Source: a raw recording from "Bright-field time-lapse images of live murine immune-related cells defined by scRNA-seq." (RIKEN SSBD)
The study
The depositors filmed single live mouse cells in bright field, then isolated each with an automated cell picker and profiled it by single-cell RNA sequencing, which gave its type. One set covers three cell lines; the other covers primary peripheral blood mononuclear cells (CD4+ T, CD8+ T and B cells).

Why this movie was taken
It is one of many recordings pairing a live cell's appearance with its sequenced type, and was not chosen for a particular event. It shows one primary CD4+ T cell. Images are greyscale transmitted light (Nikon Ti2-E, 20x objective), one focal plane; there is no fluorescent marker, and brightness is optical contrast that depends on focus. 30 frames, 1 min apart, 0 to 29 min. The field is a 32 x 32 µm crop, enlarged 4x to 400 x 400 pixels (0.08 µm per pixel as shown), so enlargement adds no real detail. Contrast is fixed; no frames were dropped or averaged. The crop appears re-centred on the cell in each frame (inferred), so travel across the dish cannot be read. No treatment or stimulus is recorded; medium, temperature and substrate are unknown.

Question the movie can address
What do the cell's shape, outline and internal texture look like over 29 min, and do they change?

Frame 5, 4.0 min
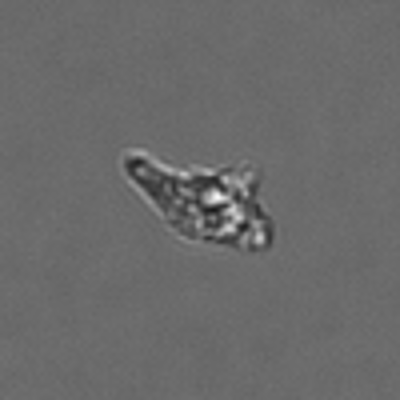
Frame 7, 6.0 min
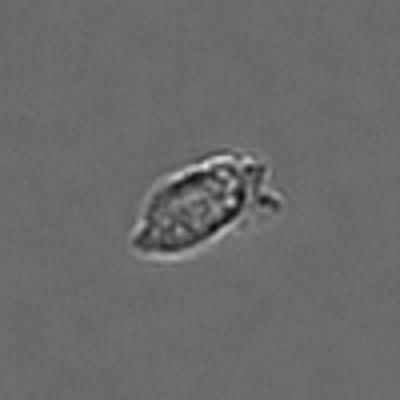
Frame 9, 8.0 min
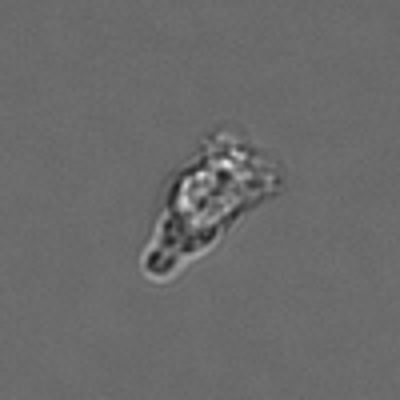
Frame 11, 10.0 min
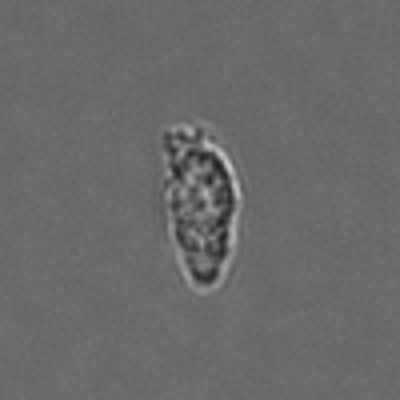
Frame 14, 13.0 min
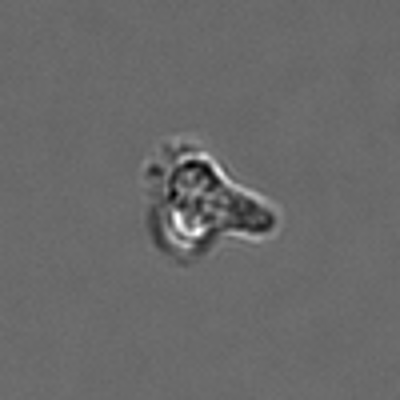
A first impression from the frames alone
The T cell turns with one handedness for about 13 min, then with the opposite handedness for about 12 min, drawing an S-shaped course. The notes treat each turn separately, but in order they are not randomly mixed. Taking the tail-to-front axis by eye, the front swings anticlockwise (as displayed) in nearly every step from 4 to 17 min, about 210 degrees in total (lower right, upper right, up, upper left, left). From 18 to 29 min it swings back clockwise by about 140 degrees (left, upper left, up, upper right). The noted course changes agree: 5-6, 8-10 and 11-13 min turn one way; 17-18, 22-23, 24-25 and 28-29 min the other. Small exceptions occur, e.g. 13-14 and 26-27 min. A simple persistent random walk with independent turns should mix left and right more often, although the number of independent turns is small. Possible causes are a long-lived left-right bias in the cell (off-axis nucleus or centrosome, asymmetric actin or adhesion), or weaving around a preferred direction set by an external cue or slow flow. This left-right memory lasts much longer than any single front. The angles are seen; the cause is inference.

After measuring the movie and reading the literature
A T cell's S-shaped path, handedness unproven
Tracked against the fixed background, one crawling T cell (1 of 1 that could be tested) curved left by about 210 degrees and then right by about 140 degrees, but one path with one switch cannot tell a left-right memory from chance or from settling onto a preferred direction.

Unmet tests come first. The claim of a left-right memory needs other crawling cells, and 0 of 5 opened movies has one for long enough. It needs neighbours in the same field to exclude drift, and none is in view. Its own test, autocorrelation of signed turns, is zero at one-minute steps.

What is seen is sound for this one cell. The crops are re-centred, but faint background texture is fixed, and matching it across 29 of 29 frame pairs recovers the path. A speck and two stationary cells support the method. The cell crawled 245 um at a median 8.4 um/min. Its axis turned about 212 degrees anticlockwise from 4 to 17 min (11 of 13 steps), then about 145 degrees back (8 of 12); a tail-based angle and the path heading show the same course. The excerpting did not make the S: background shifts are pure translations and shape and path agree. One-minute sampling can hide zigzags and full reorientations, and a single focal plane can shift the centroid of a rounded cell.

Evidence for memory is mixed. A two-arc contrast gives p about 0.01 for the axis and survives removing any single turn, but gives 0.04-0.12 for the path. At two- or three-minute steps the path turns are positively correlated, with p from 0.009 to 0.13. Two arcs beat simpler models for the axis by about 5 AICc units but not for the path. Against it, the second arc is not significant alone (p 0.08-0.09), and the axis result vanishes if any of the first four starting frames is used, because the axis jumped by up to 151 degrees then. The body is not bent to one side in either arc, although small bends would be lost in noise.

An outside influence is possible. Cells in three other movies moved down the image, and this cell's fastest consecutive steps, at 3-5 min, point that way before it crawled roughly the opposite way. But drift in this movie is unmeasured, one of those cells slowed while still round, another was changing shape, and two other cells did not drift.

The nearest opened work reports alternating turns in Dictyostelium, with a similar result in microglia. The record is silent on trajectories, and the search was short.

The path is real. Ordinary persistent crawling with one large U-turn and a looser return is the likeliest account; lasting handedness is untested beyond one cell with one switch.

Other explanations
1. Left-right memory lasting about 12 min, about 0.17. For: axis contrast p about 0.01, AICc gain 5, positive turn correlation at 2-3 min. Against: lag-1 zero at 1 min, insignificant second arc, path contrast weak, start-dependent, one cell, one switch.

2. External cue or weak drift sets a direction, about 0.2. For: cells in three other movies move down the image almost straight (headings -57 to -90 deg, 5.6-11.9 um/min, straightness 0.97 or more); the main cell, rounded-looking with a tail knob at 3 min, moved 18 and 12 um/min along about -53 deg at 3-5 min, then along 103 deg. Against: drift in this movie is unmeasured; no neighbour or speck; backgrounds did not register between movies; those movies may differ in well and time. Their motion is not a clean flow signal: the plate8_80 cell slowed to about 1-4 um/min after 11 min while still round, plate8_5 was changing shape as it moved, and plate7_40 moved the same way whether polarised or round. Two other movies show no drift. Published upstream crawling in the papers opened used 100-800 per s shear.

3. Crop, rotation or sampling artefact, under 0.03 for the S course: background matches by pure translation in 29/29 pairs, and axis and path agree to a median 10-13 deg.

4. Front and tail swapped, under 0.05 at 4-29 min; a real risk at 0-4 min, where axis and step differ by up to 148 deg.

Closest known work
Nearest opened: PMC2358978 (passages). Isolated Dictyostelium turn every 1-2 min, consecutive turns anti-correlated (-0.36), persistence about 9-10 min; heading angle is said to show small zigzag oscillations and also large increases and decreases. Same: signed turns without a cue. Differs: alternating turns, amoebae, 10 s sampling. What would be left as new is one-handed arcs of about 12 min in a T cell, not established here.
PMC3110194 (passages): zigzag preference in microglia, proposed as general for crawling cells; opposite sign to the claim, though 1 min sampling here may miss zigzags.
PMC7237209 (passages): T cells in zebrafish, with mouse T cells compared; speed and turn size vary between cells; signed-turn memory not seen in the passages read.
PMC10672806 (passages): mouse T cell turning angles and persistence in tissue; same limit.
PMC10651737, PMC6527389 (passages): T cells, including CD4+, crawl upstream on ICAM-1; wind-vane uropod. Differs: imposed strong flow, known substrate.
PMC10646312 (passages): Naegleria persistent walk with turns; no long one-handed arcs in the passages read.
PMC10942803 (abstract opening in search only; not opened): chirality of myoblasts on rings.

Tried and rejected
Lag-1 at 1 min: null, but with low power (detects 37% of simulated two-arc cells; contrast detects 83%), so it does not refute the arcs. Sign runs: 10 and 14, p 0.15 and 0.69. Whole-movie axis contrast: p 0.60-0.72; whole-movie path contrast: p 0.02-0.03, driven by two large early turns. Plain coarsening overstated correlation, so it was compared with a coarsened null. Relaxation model: does not reproduce the axis contrast (p 0.008), path allows it. Body bend: no lasting side; synthetic control recovered but noise is large. Background registration between movies: no convincing match. Other movies: no long-crawling cell.
Could not be run: repetition in polarised cells; drift of neighbours in the same field; sub-minute turning.

